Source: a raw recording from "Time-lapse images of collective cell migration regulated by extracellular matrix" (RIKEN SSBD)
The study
Human bronchial epithelial (NHBE) or MDCK cells were seeded sparsely or as stencil-shaped patches to test how extracellular matrix affects collective migration. Across the collection, conditions include a printed fibronectin zone or none, a Matrigel cover or none, and Matrigel locally carved with magnetic beads before imaging.

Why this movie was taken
It is the recording of an MDCK (dog kidney epithelial) triangular patch without a Matrigel cover; the dataset also has a triangular MDCK patch under Matrigel, apparently for comparison. Cells were seeded on a dish through a PDMS stencil, since removed, and kept in medium. One panel, greyscale phase contrast, no fluorescent marker; 4x objective, Keyence BZ-X700 with stage-top incubator. 178 frames, 5 min apart, 0 to 14 h 45 min; 5.66 µm per pixel, field 3623 x 2718 µm. Time 0 is the start of recording; the delay after seeding is unknown. No stimulus during recording is documented. Fixed contrast (gamma 0.8). At this magnification fine cell protrusions are hard to resolve. The dark spot at lower right is not identified in the record.

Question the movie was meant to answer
Without a Matrigel cover, do the outline and area of a triangular MDCK patch change over time, and how do cells at its edges, corners and interior behave?

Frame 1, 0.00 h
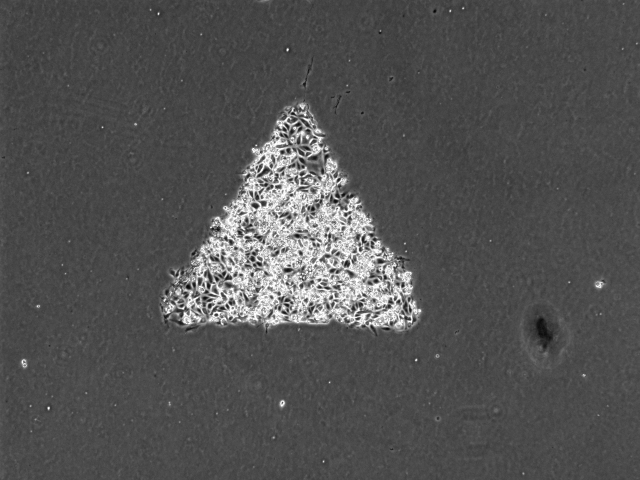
The patch is a colony of MDCK cells, dog kidney epithelium, about 1.4 mm along each side and bordered by bare dish. MDCK cells normally bind one another through E-cadherin junctions coupled to actomyosin, and grip the substrate through integrins. In other MDCK work, cells given free space extend lamellipodia and crawl outward, pulling on followers through those junctions, while contractility and cohesion hold the sheet together. With no Matrigel cover, only adhesion to the dish and to neighbours should constrain them, so the movie asks whether this balance spreads the patch, contracts it or rounds its corners.

At the start, the cells still hold the stencil's triangle, with fairly sharp corners and nearly straight sides, so little collective movement has yet altered the outline. The colony is not a mature, uniform sheet. Much of the interior is crowded with rounded, phase-bright cells, probably loosely attached or piled on others, though some could be dividing or dying. Flatter, darker, angular cells, evidently better spread, show between them and especially near the top and lower-left corners, with a small sparse area below the apex. A few elongated cells poke out along the base, perhaps beginning to migrate, while one stretch there has a smooth, taut-looking edge.

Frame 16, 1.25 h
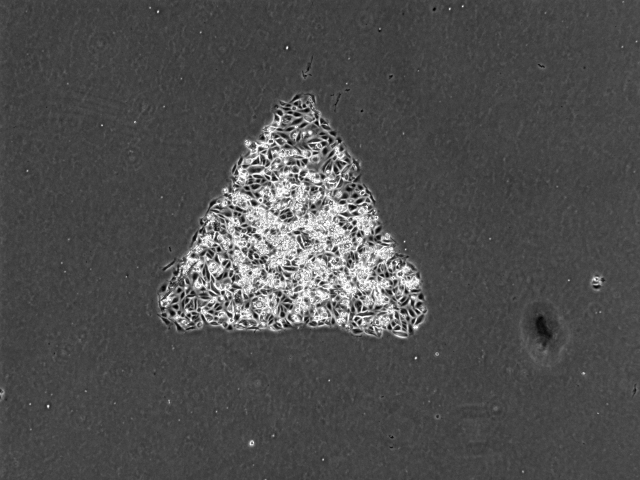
The colony is spreading outward. The margin advances fairly steadily over the interval, by roughly 30–70 µm in most places, so adhesion and crawling are outweighing contraction. Proliferation is unlikely to account for this: 1.25 h is short compared with an MDCK cell cycle. Edge cells are probably extending lamellipodia onto bare dish, though these are not resolved here.

Cells along the rim and near the corners have become flatter, darker and more angular, and this well-spread zone has widened inward, while the centre keeps its crowded, phase-bright cells. Cells with open dish beside them can spread first, and that probably relieves crowding just behind them. The sparse patch below the apex has shrunk as cells spread into it.

The triangle persists but its apex is blunter, as cells there advance and fan out. The smooth middle of the base lags behind the lower corners, leaving a slightly concave side. Taut actomyosin along that edge could restrain it, but fewer outward-crawling cells there would look the same.

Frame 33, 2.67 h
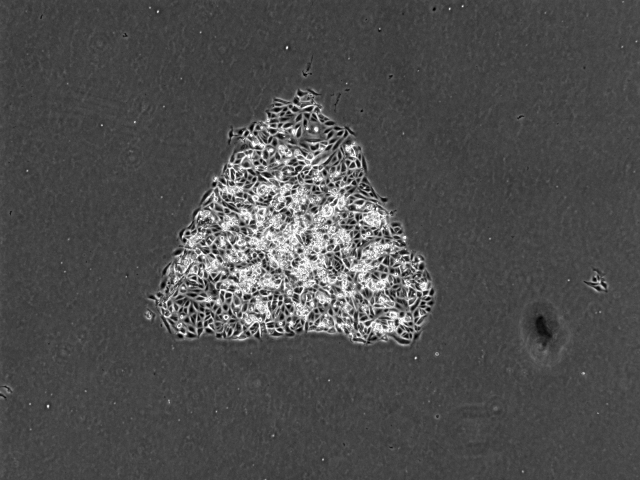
The MDCK patch keeps spreading, but unevenly. Cells move out on both flanks just below the apex, by roughly 100 µm, forming shoulders that turn the former point into a blunter, stepped end, while the tip itself gains only about 20 µm. Most of the base gains about 40–50 µm; its smooth middle advances less, so whatever restrains it slows those cells without stopping them.

Inside, flat, angular cells now reach further in and the phase-bright crowd breaks into islands, densest at the centre. Rounded cells are probably attaching and flattening as neighbours make room. A small isolated cluster on bare dish also goes from rounded to angular, mostly after 1.75 h, so these cells can spread without a colony pulling them; some of the patch's growth may therefore be delayed spreading after seeding rather than collective migration.

One rounded cell or clump passes down the left flank far too fast to be crawling, probably unattached and drifting in the medium.

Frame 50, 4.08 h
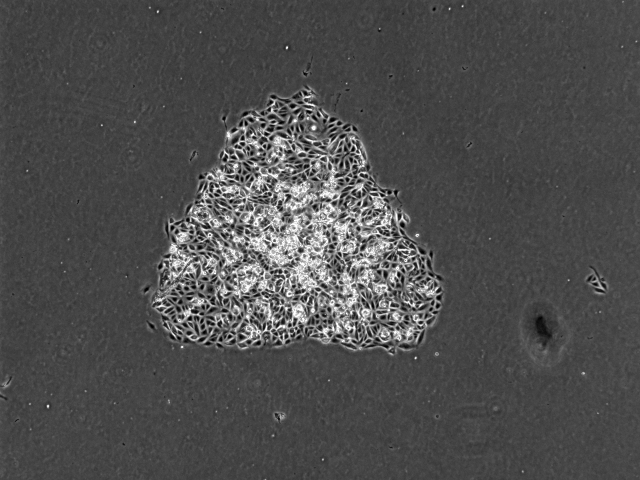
The patch keeps spreading on all three sides, but not evenly. Cells advance about 50–70 µm along most of the left flank and 45–65 µm along the lower right flank, against only about 20–30 µm on the upper right flank and 45 µm along the base. The apex tip gains roughly 20 µm, so the triangle is rounding. Crowded cells behind the faster stretches probably supply more recruits than the thinly populated tip can, though local tension could also hold the corner back.

The front is ragged. On the left shoulder one cell crawls outward but stays linked by a thin process about 100 µm long, so it outpaces its neighbours without fully parting from them; a small group protrudes as a finger from the right flank. At the base, cells left of the lagging stretch catch up, narrowing it to a notch.

Inside, angular, flattened cells now fill much of the lower third and most of the sparse area below the apex. The phase-bright islands shrink but persist centrally, consistent with crowding easing inward from the edge.

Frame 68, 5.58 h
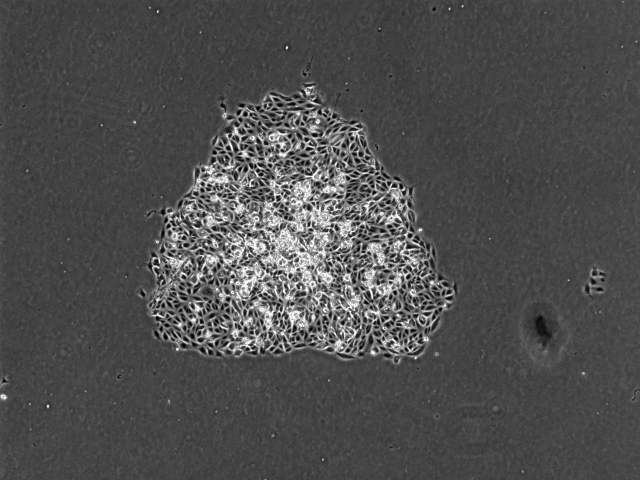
The MDCK patch keeps spreading at a similar pace, and followers now catch up with the boldest edge cells. On the right flank, cells move about 80–90 µm into the recess between the shoulder and the earlier finger, absorbing most of the finger into a smoother front. On the left shoulder, the margin likewise nearly reaches the cell that had crawled ahead. Intact cell–cell adhesion would explain this coordination, though simple filling of nearby free space could too.

The lower-right corner advances about 60–80 µm, while the apex tip scarcely moves and holds a few rounded, phase-bright cells. Tension at corners is therefore not a general brake; local cell supply or attachment may matter more. The notch advances about as fast as the rest of the base (40–50 µm), so it persists without deepening.

Inside, polygonal, flattened cells occupy most of the upper third, while bright islands shrink toward the centre. Cells are also dividing: in the isolated cluster one rounds up near 4.7 h, splits into two bright bodies by about 5 h, and these have flattened by the end. A cell at the patch's lower-right rim rounds up from about 5.2 h, probably entering mitosis.

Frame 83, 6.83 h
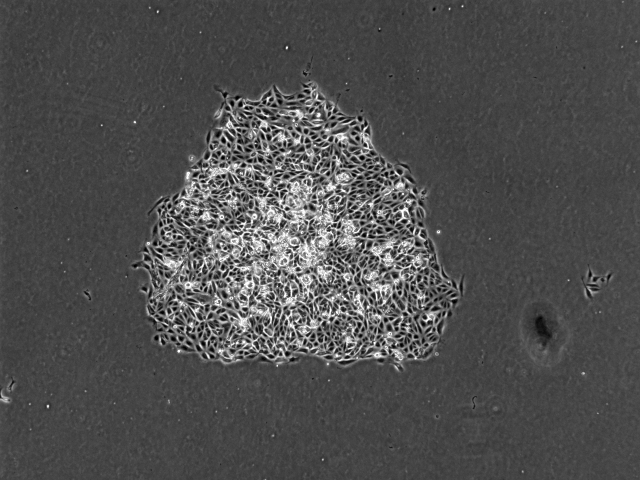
The patch keeps spreading, and the formerly stalled apex joins in. The rounded, phase-bright cells at the tip flatten late in the interval, so delayed attachment probably contributed to its slow advance. Across the top, pointed cells now separate concave arcs of margin. In other epithelia such scallops often mean actomyosin tension between well-anchored cells, but uneven crawling could also produce them. The left-shoulder cell is now broadly joined to the colony.

The flanks still advance most, about 40–70 µm at mid-height, against an average of about 35 µm along the base, where the notch is shallow but still present. Inside, flattened polygonal cells crowd around smaller bright islands, so spreading continues to reach inward.

Division goes on alongside migration. The cell that had rounded up at the lower-right rim resolves and flattens near 6.1–6.5 h, and one of a separate pair at the far edge of the field rounds up and splits at about 6.1 h. The isolated cluster's cells elongate and splay outward while staying in contact, showing motility without the colony.

Two thin, dark bodies cross bare dish at about 7–12 µm/min, much too fast for typical MDCK crawling. They are probably drifting material, so they are not good evidence of cells escaping the sheet.

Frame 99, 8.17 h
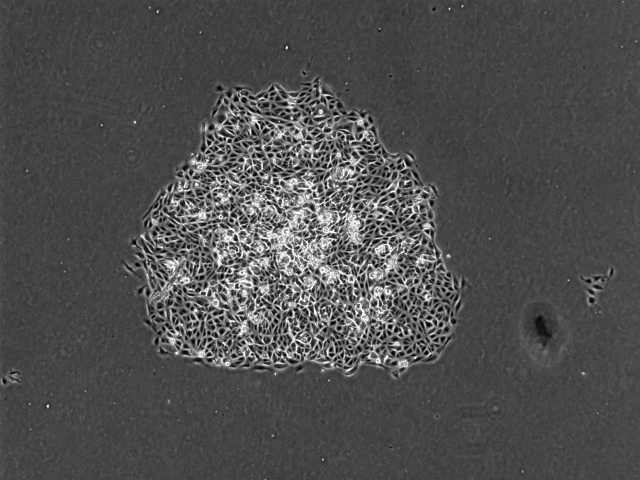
The patch keeps spreading, as much by filling between its leading points as by pushing them outward. Across the top, the outer left point barely moves and the apex spike gains about 30 µm, while cells fill most of the arcs between them, leaving a broad, flatter end. Any tension in those scallops was therefore not strong enough to hold followers back. On the lower right flank, the foremost cells stall while those below catch up. Along the base, cells advance about 40 µm and the old notch is now hard to pick out.

Growth remains uneven. Pointed cells on the upper right flank lead by about 60–70 µm, leaving a smooth concave recess behind the shoulder, where a taut edge or fewer outward crawlers would look alike. Cells on the left flank gain roughly 50–60 µm.

Inside, a large bright island above centre breaks up into polygonal cells mostly by 7.5 h, but another to its right stays compact, so crowding eases patchily. The isolated cluster's cells splay further apart, showing weaker cohesion than the patch.

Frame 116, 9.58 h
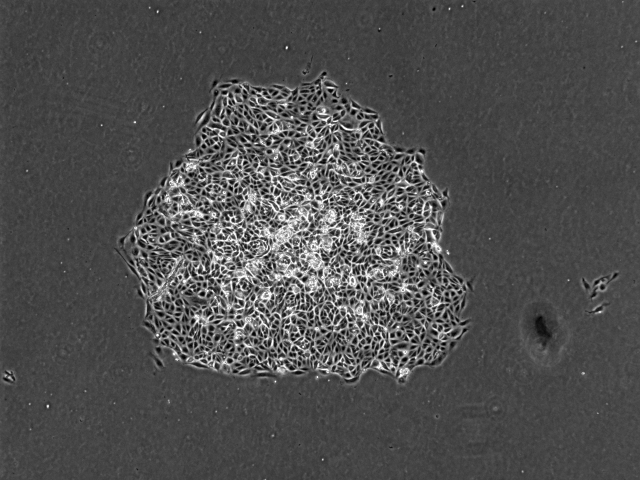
The patch keeps spreading, with cells at protruding points now drawing ahead of those in the recesses, so the right side becomes lobed. Points along the upper and middle right flank advance about 60–70 µm, while cells in the recess above the lower-right corner move little. Rounded, phase-bright cells sit there, so poor attachment may contribute to the lag, although tension along that edge is also possible. The base gains about 35–40 µm.

Cohesion loosens locally. A dark cell that has crawled ahead of the lower-left corner stays tethered by a thin process until about 8.8 h, then stands apart from about 9.2 h and elongates on bare dish. On the left flank, slender cells lie along the margin instead of pointing outward. In the isolated cluster, the lowest cell parts from the others.

Inside, the lower third becomes a more even sheet of polygonal cells. Near the upper right margin a cell that had just rounded up splits by about 8.5 h, so the well-spread rim is still producing new cells. Bright islands persist near the centre, and the compact one to its right is dimmer but still present, so crowding there resolves slowly.

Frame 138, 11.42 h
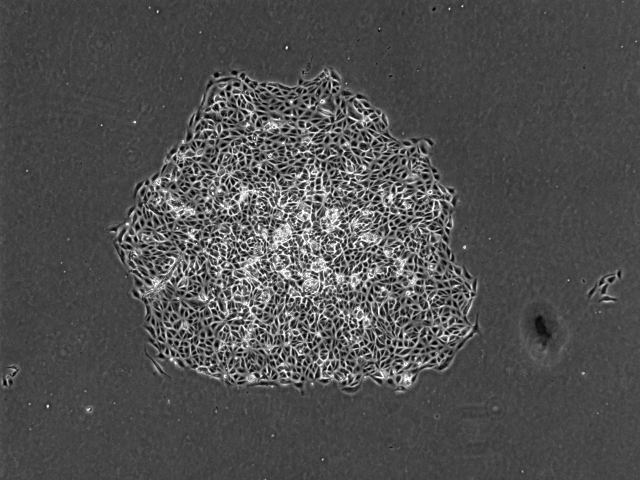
The MDCK patch keeps spreading, and the stretch of margin that had stalled starts moving again. In the recess above the lower-right corner, cells gain roughly 55–70 µm, against about 35–45 µm at the points on either side, so the recess becomes only slightly shallower. The rounded, phase-bright cells at that edge are largely gone, which fits late flattening as the cause of the lag, though some may have detached. Any taut edge there did not stop them. The base gains about 50 µm, while cells in the arc below the apex barely move, so its two points stand out.

On the left flank, the margin catches up with the slender cells, but the cell beside the lower-left corner still stands apart and stretches into a long spindle. Inside, the compact island right of centre breaks up after 10.5 h while the central one persists, so relief of crowding still works inward.

In the isolated cluster, the lowest cell draws back toward the others, so that split was not lasting dispersal. It rounds up partly near 11 h but spreads again by about 11.3 h without dividing, so rounding alone is not proof of mitosis.

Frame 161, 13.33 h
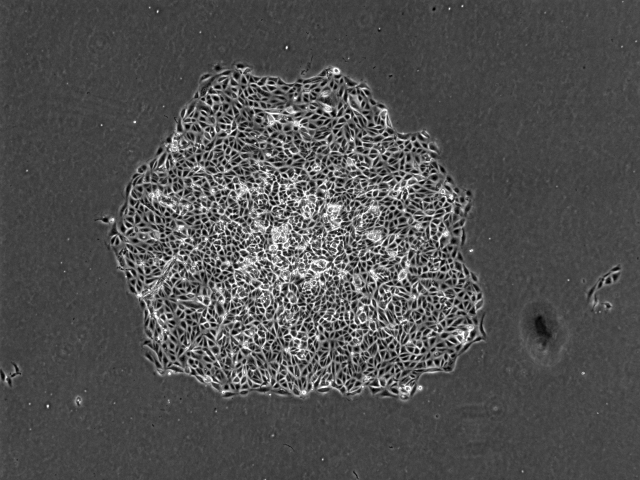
The MDCK patch keeps spreading without an obvious slowdown, and a run of cell divisions now shows along its rim. At least four cells at the left flank and base round up between about 11.7 and 12.3 h and appear to split within about half an hour, so proliferation is adding cells to the advancing edge. The single cell beside the isolated cluster does the same, rounding near 11.8 h and becoming two by 12.3 h. A cell at the apex rounds up by 12.7 h and stays round.

The outline rounds further as cells fill the side recesses. Cells advance about 50–80 µm on the upper left flank, 75–100 µm in the middle right recess, and about 50 µm along the base. The arc below the apex moves again, by roughly 25–35 µm, so its earlier stall was not lasting restraint. The stepped recess on the upper right now lags most.

The spindle-shaped cell off the lower-left corner rounds up near 12 h, withdraws its long arms and settles against the corner, so it probably rejoins. Farther up, a pointed edge cell separates ahead of the left margin from about 12.3 h. Inside, the lower half is more even, while compact central clumps persist, perhaps cells sitting on others with no dish to reach.

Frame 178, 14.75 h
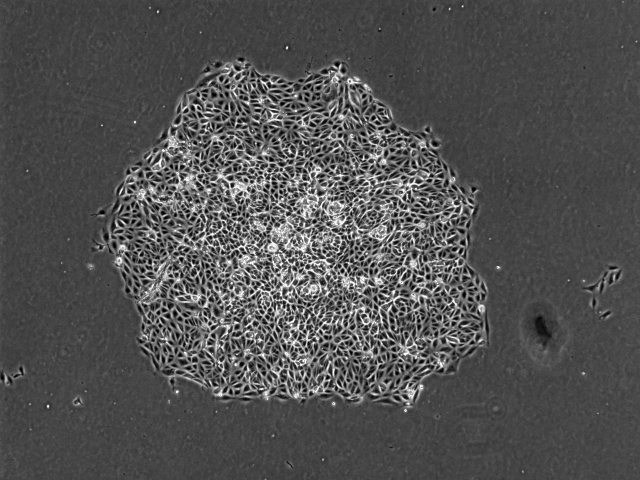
The MDCK patch is still spreading as recording ends, though somewhat more slowly. The left flank leads, gaining about 35 µm in its upper half and 50–60 µm in its lower half, against about 30 µm along the base and 20–25 µm on the right. Cells in the stepped recess on the upper right move only about 10–40 µm, so that step survives; a taut edge or fewer outward crawlers would look alike. The arc below the apex moves little, leaving its two points prominent.

At the left flank a few cells now protrude separately, while a bright rounded body beside them moves along at about 3 µm/min, too fast for typical crawling; probably a shed cell. The rounded apex cell breaks up into two parts at about 13.5 h, and two flattened cells lie there by 14.6 h, as division would leave. In the isolated cluster the two new cells spread into elongated cells by the end.

Central clumps shrink but persist. Beside one, a bright ringed body about 50 µm across brightens further; it was present before this interval and neither splits nor flattens, so it is probably not a mitotic cell, perhaps a piled or extruding clump. Overall, the uncovered triangle has become a rounded, scalloped sheet of about three times its starting area, mainly by spreading, with division contributing.

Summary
The MDCK patch works as an adherent sheet: its cells grip the dish, crawl into free space and remain mostly joined to neighbours. At 0 h it was a sharp triangle packed with rounded, phase-bright cells. Edge cells flattened and the margin advanced by 1.25 h; shoulders formed on both flanks by 2.67 h. Spreading and relief of crowding then worked inward, so polygonal cells replaced much of the bright interior by 6.83 h and nearly all by 14.75 h, apart from small central clumps.

The front repeatedly alternated between pointed advance and filling of recesses: fingers and scallops at 4–7 h, lobes at 9.58 h, smoothing by 13.33 h, with one step left on the upper right. Most cells stayed with the sheet, although a few stood apart at the left margin and one returned.

Early growth came mainly from spreading and migration, probably including delayed post-seeding attachment. Cells outside the patch divided from about 5 h, and rim cells rounded up and appeared to split from about 6 h, with a run of them near 12 h, so division contributed. Division inside the crowded early patch could have gone unseen. Junctions, protrusions and forces were not resolved.

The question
The outline and area clearly change. The patch grows from about 1.1 mm² (0 h) to 1.7 (4.08 h), 2.2 (6.83 h), 2.8 (11.42 h) and 3.3 mm² (14.75 h), threefold, while the triangle becomes a rounded, scalloped sheet. Area rises almost steadily, but the front slows from about 30–50 µm/h to about 20–30 µm/h as the perimeter lengthens; other freely expanding MDCK sheets settle near 30 µm/h [PMC7498264]. Overall the flanks advance about 480–520 µm and the base about 420 µm. The apex tip and the lower-left corner gain only about 100–150 µm, the lower-right corner about 400 µm. Interior cells flatten as crowding eases inward.

The movie answers the descriptive question clearly, but the mechanism only partly. In the dataset's Matrigel-covered triangle, area rises from about 1.1 to 1.3 mm² by 6 h, then stays flat to 20 h, and the triangle is kept. Lack of a cover therefore goes with sustained spreading, but this is one patch of each, and the covered one started less crowded.

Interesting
First, two of the three corners lagged far behind the sides. In other work, MDCK cells at sharp convex edges also moved more slowly than those at straight or concave edges [PMC4831833], and edge speed fell at high curvature [PMC7498264]. The third corner kept pace, so curvature alone is not enough; sparse or poorly attached cells at the tip could add to it, as could tension. I am confident of the difference, unsure of the cause. Replicate triangles with uniform density, plus traction imaging or mild myosin inhibition, would test it.

Second, a thin streak inside the left side, close to the original stencil edge, is visible from about 1 h to the end. It travels outward with the cells, by about 100–145 µm after 4.08 h, while marks on the dish stay still, and its lower end remains near the margin. It is therefore carried by the sheet and is not a scratch in the dish; piled cells or residue stuck to them are guesses. Confocal sections would distinguish these.

Third, the isolated cluster's cells splay and regroup while patch cells mostly stay together, and a second small group at the field's edge does likewise, suggesting that cohesion depends on colony size or density. This is tentative, from two small groups. E-cadherin imaging and tracking across colonies of graded size would test it.

